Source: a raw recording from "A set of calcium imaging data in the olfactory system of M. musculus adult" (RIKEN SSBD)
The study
In vivo two-photon GCaMP imaging in adult mice of sensory neuron cell bodies, their axon terminals in glomeruli, and mitral/tufted cells. The collection was made to compare activity during nasal airflow (natural breathing, artificial sniffing or continuous flow) and during odors at several dilutions.

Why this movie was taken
It is one recording of many, not chosen for what it shows, and may be uneventful. It films the olfactory bulb of a living mouse, mitral/tufted cells (dendrites in glomeruli, inferred), with octylamine 1:100 and periodic airflow, one artificial sniff per 0.6 s (odor, dilution and airflow inferred, mainly from file labels). The series also has a continuous-airflow recording. GCaMP variant and genotype are not given. Both panels show the same 509 x 24 µm strip (0.66 µm per pixel, enlarged 3x). Top: fluorescence (gray), lightly smoothed. Bottom: dF/F against the mean of 47-52 s, 4 µm blur: black no change, red +30%, yellow +80%, white +150% or more, blue -25%, cyan -50%. 207 frames, 0.106 s apart, each the mean of 3 scans, cover 47.0-68.8 s of a 76 s recording. Stimulus times are not recorded; odor onset near 54 s is inferred from sampled trials of the series. There is no breathing trace and no motion or bleaching correction; detector offset is not subtracted.

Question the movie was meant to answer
Does fluorescence along the strip change during periodic airflow and around the inferred odor time, and if so where, when and in which direction?

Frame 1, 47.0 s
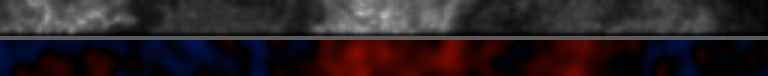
The strip probably crosses several glomeruli of the olfactory bulb, where olfactory sensory axons release glutamate onto the apical dendrite tufts of mitral and tufted cells, under control by local inhibitory interneurons. Axons converging on one glomerulus generally express the same odorant receptor, so each glomerulus and its output cells form a channel. GCaMP in these dendrites reports calcium entering during synaptic drive and spiking. It follows spikes only indirectly, and falls when excitation wanes or inhibition grows. Airflow alone can drive this circuit, because sensory neurons also respond to nasal air pressure, thought to be the main source of breathing-locked activity in the bulb [PMC8007577]. The experiment asks how octylamine changes activity already paced by a sniff every 0.6 s, or about six frames.

At 47.0 s, about 7 s before the inferred odor onset, the dendrites are already unevenly active. The brightest patch, mid-strip and about 95 µm long, is glomerulus-sized, and its calcium signal sits only about 10% above its own 47-52 s mean. Part of a dim neighbour is raised by a similar amount or less, while tissue toward both ends stays within a few percent of its mean. This would fit airflow-driven activity in selected glomeruli, but one frame cannot separate a sniff-locked signal from spontaneous activity, slow drift or tissue movement. Resting brightness also reflects GCaMP expression and focus.

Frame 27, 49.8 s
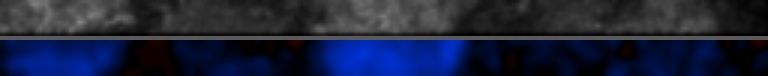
Before any expected odor, two glomerulus-sized territories are rhythmically gaining and losing calcium signal: the bright mid-strip patch, and the bright end patch on the side away from the dim neighbour. Both are low at 47.4 and 48.0 s, about 15-20% above their means at 48.4 s, and about 15-20% below by 49.3 s. Across the first 2.8 s each channel completes regular cycles about 0.6 s long, from roughly 25% below its mean to 20-25% above, as expected if each artificial sniff drives them.

At 47.0 and 48.8 s, the same point in that cycle, the mid-strip dendrites are about 10% up while the end patch is at its mean. These channels may therefore peak at slightly different sniff phases. The end patch is not quiet, as its first frame suggested.

The present low at 49.8 s, with both territories 10-15% below their means, is the falling limb between inputs rather than sustained inhibition, because the reference mean includes the peaks. Fine structure stays in place and intervening tissue changes by only a few percent, which argues against gross movement, but focus shifts remain possible.

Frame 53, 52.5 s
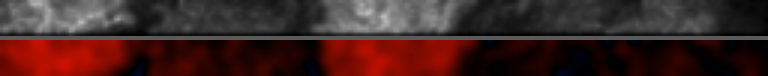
The mitral/tufted dendrites are still cycling with the airflow before the inferred odor. The repeated highs and lows show no build-up, so the high at 52.5 s is probably another sniff-driven calcium peak, not a new response. Both bright glomerular territories are high at 50.2, 50.7 and 52.5 s, roughly 17-25% above their means, and low at 51.1 and 51.6 s; all fit the same 0.6 s cycle.

The suspected phase difference gains support. At 51.1 s the end patch is the lower of the two, at 51.6 s the mid-strip patch is lower, and at 52.1 s the end patch is near its mean while mid-strip remains below. Cycle after cycle, the mid-strip dendrites rise and fall ahead of the end patch, but by only about 0.03 s, a third of a frame. Receptor-neuron latency, local inhibition or calcium kinetics could set so small a lag. Its consistency on both rise and fall argues against a shared focus shift as the sole cause.

Tissue between them follows only weakly, by about 5-10%, perhaps through weak drive or out-of-focus signal.

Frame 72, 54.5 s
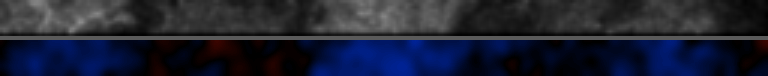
The mitral/tufted dendrites are still following the airflow rhythm, with no clear octylamine response by 54.5 s, just past the inferred onset. The two bright glomerular territories fell together from about 20% above their means at 52.5 s to about 25% below at 52.8 s, then were 20-25% above at 53.1 s. Such fast reversal fits separate sniff-driven calcium transients, with clearance between them.

The small lag between channels persists: mid-strip dendrites lead on the rise (53.6 and 54.2 s) and on the fall (53.9 s), when the end patch is still at its mean. The dim neighbour's outer part also dips by about 10% at 53.9 and 54.5 s. It has done so on most earlier sniffs, so it is probably weakly sniff-coupled.

Drive to the bright territories is not weakening. Their peaks at 53.8 and 54.3 s still reach about 15-20% and their troughs about 25% below, within the range of earlier sniffs. The neighbour's outer part barely rises above its mean on these last two sniffs, but its earlier peaks were small and variable.

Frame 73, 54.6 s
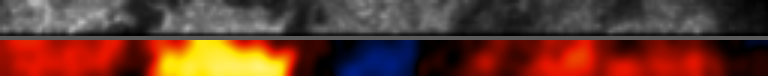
The mitral/tufted dendrites now break from the airflow rhythm, probably as the first octylamine-driven input arrives. Between the end and mid-strip patches, a roughly 90 µm territory jumps within one frame from near its mean to about 80-95% above it. The earlier "intervening tissue" with weak or out-of-focus signal is therefore better read as a glomerulus of its own, poorly driven by air alone. Such an abrupt, bounded rise suggests synchronous glutamate release from receptor axons tuned to this odor.

The end patch and dim neighbour also rise, to about 20-30% above their means. At this point in the 0.6 s cycle (49.8, 51.6 and 52.8 s) the end patch was as much as 25% low, so ordinary sniff drive does not explain its gain.

Mid-strip dendrites look unmoved, at about 5% below their mean, but at this phase air alone left them about 25% below. Their trough has been cut short, so they probably receive some early excitation too, from odor or from a pressure step as the stimulus switches. No inhibition is visible there yet. The very unequal rises and stable texture argue against a strip-wide brightness or focus change. One frame cannot show whether the response lasts.

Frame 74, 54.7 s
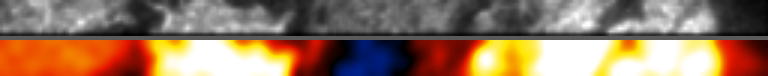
The octylamine-evoked response is spreading to more mitral/tufted channels and strengthening. In the dim neighbour, dendrites that were only about 20-30% above their mean now reach 80% to over 150% across roughly 165 µm. A narrow, less active seam suggests at least two glomeruli rather than the single one assumed earlier. Their low resting signal therefore did not mean weak responsiveness.

The first responder, between the end and mid-strip patches, has also climbed, to about 130-150%. Its surge came one frame before the dim neighbour's, perhaps because its receptor neurons bind octylamine better and reach threshold sooner. The end patch rises more modestly, to about 45%, at a phase when it was about 20% low in air.

The mid-strip core stays about 8% below its mean, as it did at this phase in air, so lateral inhibition remains unproven. Its flank toward the dim neighbour rises to 15-20%, where air alone left it near 10% below. Either this channel is weakly excited along that border or it collects light scattered from the very bright neighbour.

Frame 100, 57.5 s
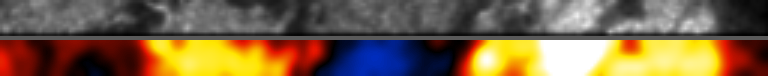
Octylamine drive persists in the selected mitral/tufted channels for about 3 s, as calcium pulses on a raised floor, one every 0.6 s as in air. The first responder swings between about 50-70% and 130% or more above its mean. The dim neighbour's outer part falls to about 50% at 57.1 s, reaches about 145% at 57.4 s and is falling again by 57.5 s, while its inner part stays strongest, mostly beyond 150%. Each sniff, or a pulsed odor supply, probably renews input before calcium clears.

The end patch is also driven, but its response adapts: successive peaks sink from about 45% to 30%, while its troughs drift from slightly above its mean to about 10% below. Receptor adaptation or growing inhibition could each do this.

Mid-strip dendrites keep pulsing, with smaller peaks. They missed their first expected peak at 54.9 s, then reached about 10% (the core only 0-3%) where air alone gave 20-25%; troughs stay near 25% below. This suggests odor-time suppression of its sniff drive, through interglomerular or granule-cell inhibition or reduced receptor input. In companion recordings with continuous airflow, octylamine raised this channel by about 15-20% after a larger onset peak, so simple steady inhibition by the odor is unlikely.

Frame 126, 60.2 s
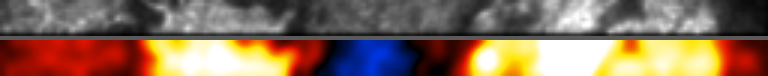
The octylamine response has become a nearly steady, paced state: the responsive mitral/tufted channels pulse once per 0.6 s cycle with only slow run-down. Frames 1.8 s (three sniffs) apart nearly match, 57.5 with 59.3 s and 58.4 with 60.2 s. The first responder reaches about 130% on each cycle and empties to 45-50% between, its peaks slipping by only a few percent. The dim neighbour's outer part swings between about 40% and 140%, as expected if each sniff or odor pulse renews receptor-axon drive. Its inner part still exceeds 150% at most peaks but empties further between them than at first, to about 105-120% at its lowest.

The end patch continues to adapt. Its peaks hold at 20-25%, as in air alone, but its troughs deepen from about 10% to 20% below its mean, so its odor-driven gain is gone.

Mid-strip dendrites keep their sniff rhythm at reduced height. The core peaks near its mean, where air alone gave 20-25%, and falls to about 30-35% below between sniffs. This supports persistent suppression or lost input. Its flank toward the dim neighbour still peaks at 15-20%, perhaps from scattered light.

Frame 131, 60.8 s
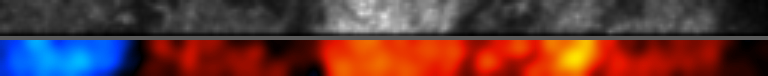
The octylamine drive appears to be ending, about 6 s after the first response, and the mid-strip mitral/tufted channel is released at the same moment. The first responder has dropped from about 120% at 60.3 s to about 15% above its mean. The dim neighbour has fallen to about 20-30%, except for its inner part near 60-70%. The early part of this fall was an ordinary trough; the usual renewal then failed to come, as expected if receptor-axon input stops and calcium is cleared.

Mid-strip dendrites jump within one frame from about 10% below to 40% above their mean. Air alone, at this point on the rising limb, gave only 5-10%, and even its peaks only 20-25%. The airflow timing is therefore kept and the response enlarged. Release from odor-time inhibition would explain this, but a receptor-neuron off response or a pressure step as the stimulus switches also fits. In companion recordings with continuous airflow the channel shows no overshoot when odor drive ends, so the sniff itself is probably needed.

The end patch falls to about 33% below its mean, where air alone had it near its mean. It was already in its trough before the mid-strip jump; what is new is that it does not recover. These opposite changes, with stable texture, argue against a shared focus shift.

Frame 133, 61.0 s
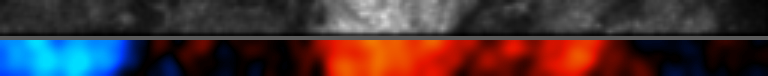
The octylamine-driven excitation is now nearly gone. The first responder and the dim neighbour's outer part settle at about their means by 61.0 s, at a phase when odor pulses would have renewed their calcium. The neighbour's inner part is slowest, falling from about 70% to 40% at its brightest core, probably because it started higher or its input lingered.

Mid-strip dendrites peak at about 55-60% at 60.9 s and ease to about 40% at 61.0 s. The peak comes when the airflow cycle predicts one but is more than twice the air-alone height. This looks like one enlarged sniff transient riding on release from inhibition, although an off response or a switching artifact in airflow still fits.

The end patch sinks further, to 40-45% below its mean, whereas at this phase in air (48.4 and 50.2 s) it was about 15-20% above. It has therefore missed its airflow peak, which points to active inhibition or lost receptor input rather than an ordinary trough. Inhibition recruited by the mid-strip rebound could contribute to this missed peak, but loss of odor drive alone could also uncover it.

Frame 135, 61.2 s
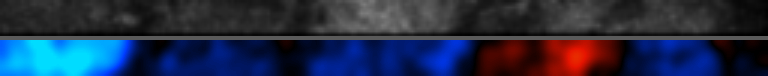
The mid-strip mitral/tufted dendrites are finishing their post-odor transient. Their calcium falls from about 40% above the mean to 10-15% below within 0.2 s, and slightly lower on the flank toward the dim neighbour. Air-only troughs came at this phase (49.3 and 52.8 s), so the rebound probably lasted one enlarged sniff cycle and kept the airflow timing. It is not a sustained off discharge, though a brief off response still fits.

The end patch stays flat at about 45% below its mean, so its fall has levelled off. It skipped a whole airflow peak, then showed no further dip, as if its sniff-driven calcium had already drained away. Lasting inhibition or receptor silence after odor could each do this.

The first responder and the neighbour's outer part sit about 10% below their means, near an ordinary trough. Only the neighbour's inner part remains raised, at about 25-30%, and it now declines slowly, suggesting residual drive or slow calcium clearance there.

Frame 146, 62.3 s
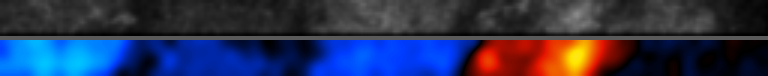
The mitral/tufted channels are returning to the air rhythm unevenly, and the dim neighbour's inner part is being excited again after the odor response had faded. Its core drops to about 25% above its mean by 61.4 s, then climbs to about 70% over 0.9 s. It climbs in steps, up at 61.6-61.8 s, level to 62.1 s and up again, so the renewed drive is already sniff-modulated; the steps come while mid-strip is falling. Slow calcium clearance, as I suggested at 61.2 s, cannot explain a renewed rise. A delayed off response, rebound from inhibition or lingering odor probably could.

Mid-strip dendrites again follow airflow: they peak at about 8% above their mean at 61.5 s and 3-5% at 62.1 s, with a trough about 30% below in between and a new fall to 25% below at 62.3 s. Timing is kept but peaks are well under the 20-25% seen before odor, so drive is probably still reduced.

The end patch misses a second airflow peak, then recovers briefly to about 25% below its mean at 62.1 s, an expected peak phase, before sinking again. This suggests sniff coupling is returning through persistent inhibition or weak receptor input. The first responder stays about 10-15% low, so the renewed excitation is channel-specific.

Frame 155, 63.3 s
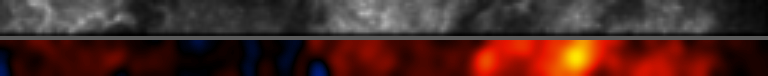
The mitral/tufted channels suppressed after octylamine are regaining their sniff-driven calcium. End patch dendrites rise from about 40% below their mean at 62.5 s to about 10% below at 62.7 s, sink to about 35% below, then reach 5-10% above at 63.3 s, one sniff later. Successive airflow peaks are therefore growing, as expected if inhibition wanes or receptor input recovers. Troughs remain deep, so recovery is incomplete. Mid-strip dendrites follow the same cycle, from about 30% below to 10% above, half their air-alone height.

The dim neighbour's inner part stays excited and is now clearly paced, but nearly in antiphase: its core dips to about 55-60% at 62.7 s and peaks near 100% at 63.0 s, when the other two channels are low. Its activity is probably sniff-modulated late drive or rebound, timed by delayed input or local inhibition.

At 63.3 s its outer part also rises to about 15-20%, and the first responder returns to its mean. This shared lift may include a small focus shift, but the inner part's opposite swings argue against that explaining the whole cycle.

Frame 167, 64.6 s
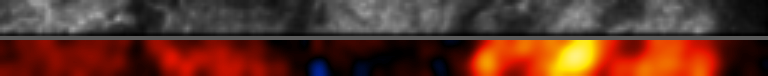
The late excitation is no longer confined to the dim neighbour's inner part: the other octylamine-responsive mitral/tufted channels are joining it, sniff by sniff. Near the same phase (63.3, 63.9 and 64.6 s), the first responder goes from its mean to about 10% and then nearly 20% above it, and the neighbour's outer part from about 15-20% to 30% and 40%. Re-engagement of the odor-tuned set favours lingering or returning odor, or an odor-triggered after-response. Sniff pulses are not required: in companion recordings with continuous airflow the same channels re-excite smoothly after odor drive ends. Sniffs may shape the rise rather than cause it.

The inner part grows too, its core peaking near 130% at 64.1 s. It peaks about 0.2 s after the end patch, so its antiphase probably reflects delayed input or slower calcium. Its rise while others fall argues against focus shift alone.

End patch peaks grow to about 15%, with troughs shrinking slowly. Mid-strip peaks vary between about 2% and 10%, against 20-25% before odor, with troughs near 30% below. Mid-strip recovery is therefore only partial, possibly through continuing suppression or reduced receptor input.

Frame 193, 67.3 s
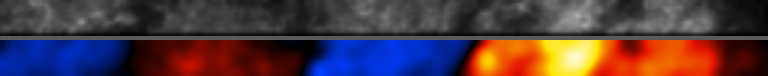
The mitral/tufted network now runs in two modes: the end channel is back on an almost normal air rhythm, while the octylamine-tuned channels stay excited. At 66.9 s the end patch reaches about 25% above its mean, as before odor, with troughs near 20-25% below. Mid-strip keeps the rhythm but not the height: its peaks reach at most about 10-13% and its troughs fall to nearly 30% below, so it remains partly suppressed or under-driven.

Late excitation still creeps upward. At matching phases (64.6 and 66.4 s), the first responder rises from about 20% to 35% and the neighbour's outer part from about 40% to 60%. The neighbour's inner core reaches about 145-150% at its peaks, as at 65.9 s when mid-strip is near its lowest. The outer part peaks about 0.1 s before it, long after the end and mid-strip peaks, suggesting a shared, delayed drive.

This is not a simple repeat of the odor state: the first responder is much weaker and falls to within 10% of its mean between sniffs. A weak odor residue or return, or a slow after-response within the bulb, fits these data; increased sensitivity to airflow remains possible.

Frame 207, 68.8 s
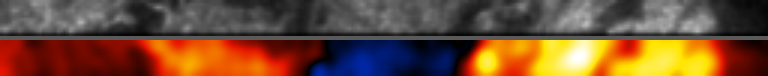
The mitral/tufted network ends the movie still paced by airflow but not reset to its pre-odor state. The end patch is nearly restored: it peaks about 16-23% above its mean at 67.5, 68.1 and 68.7 s, in step with the pre-odor cycle, with troughs near 20% below. Mid-strip dendrites are not. Their last three peaks reach only about 3-7%, against 13% at 66.9 s and 20-25% in air before odor, while their troughs still fall to nearly 30% below. Peaks this brief are sampled coarsely, so the shortfall is clearer than any further decline.

The octylamine-tuned set keeps gaining: comparing 66.4 with 68.8 s, the first responder goes from about 35% to 45%, with a peak near 53% just before, and the neighbour's outer part from about 60% to 80-85%. The first responder nearly empties between sniffs (about 10% at 67.8 s), unlike its raised floor during odor.

Weak mid-strip peaks alongside this growth are compatible with continuing lateral inhibition, though reduced receptor input or slow signal loss could also explain them. Returning odor remains unproven.

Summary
In these presumed glomeruli, receptor axons excite mitral/tufted dendrites, while local inhibition shapes their output. GCaMP reports the resulting dendritic calcium. From 47 to 54.5 s, the end and mid-strip channels cycled about 20-25% above and below their means with the 0.6 s airflow, mid-strip leading by only about 0.03 s.

At 54.6 s, probably as octylamine arrived, the territory between them jumped 80-95%. The dim neighbour, probably at least two glomeruli, followed at 54.7 s. Both then pulsed every 0.6 s on a raised floor, with peaks of about 130% to over 150%, until about 60.3 s, with slight run-down. The end patch was driven too, to about 45%, but its gain faded over about 4 s. Mid-strip dendrites kept pulsing with peaks cut from 20-25% to about 10% or less, probably inhibited or deprived of input.

By 60.8 s excitation collapsed, mid-strip made one enlarged peak of 55-60% and the end patch sank to about 45% below. From 61.4 s late excitation began in the neighbour's inner part, later joined by the first responder and the outer part, and still growing at 68.8 s. The end patch regained its rhythm almost fully; mid-strip peaks stayed at half their size or less.

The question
The movie answers partly. Where, when and in which direction calcium changed is clear; the cause is less so. Air-only cycling is strong in the end and mid-strip channels (highs at 48.4 and 52.5 s, lows at 51.6 and 52.8 s) and weak elsewhere. Around the inferred odor time, the first responder and dim neighbour rise (54.6-60.2 s), the end patch rises and adapts, and mid-strip loses peak height. At 60.8 s these directions partly reverse, and by 68.8 s the odor-responsive channels other than the end patch are raised again.

Companion recordings help with the airflow effect. A second periodic trial repeats the main sequence. Two continuous-airflow trials show almost no 0.6 s cycling before odor, which ties the cycling to the airflow pulses. There octylamine still drives pulsed responses, now strongly including the end patch; it raises mid-strip slightly, and no mid-strip overshoot follows. Pulses during octylamine may therefore come partly from a pulsed odor supply.

Without stimulus or breathing records or a blank trial, octylamine itself is inferred. Opposite changes in neighbours and stable texture argue against movement as sole cause, but small focus shifts remain possible.

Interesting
1. Octylamine-responsive dendrites become active again after their first response ends, and the activity grows through 68.8 s. It also develops in continuous airflow, so sniff pulses are not needed. Lingering or returning odor, a slow after-response or altered inhibition could explain it. The regrowth is clear; its cause is not. Record odor concentration with a photoionization detector, image receptor terminals, and stop airflow after odor.

2. Mid-strip peaks shrink during odor, then overshoot in one enlarged sniff cycle at 60.8-61.0 s. This suggests release from inhibition, though a receptor off response or a pressure step at valve switching also fits. I am moderately confident of suppression, less of rebound. Because octylamine raises this channel in continuous airflow, suppression may act mainly on its sniff-driven input. Repeat trials with receptor-terminal imaging and blank valve switches, and block GABA receptors locally.

3. The end patch misses airflow peaks at about 61.0 and 61.6 s, then recovers over successive sniffs. A similar fall follows octylamine in continuous airflow, without a mid-strip overshoot, so that overshoot is not required. Either delayed inhibition or silenced receptor input could cause it. The loss is clear and its mechanism unknown. Compare receptor terminals with mitral/tufted dendrites and vary odor duration.

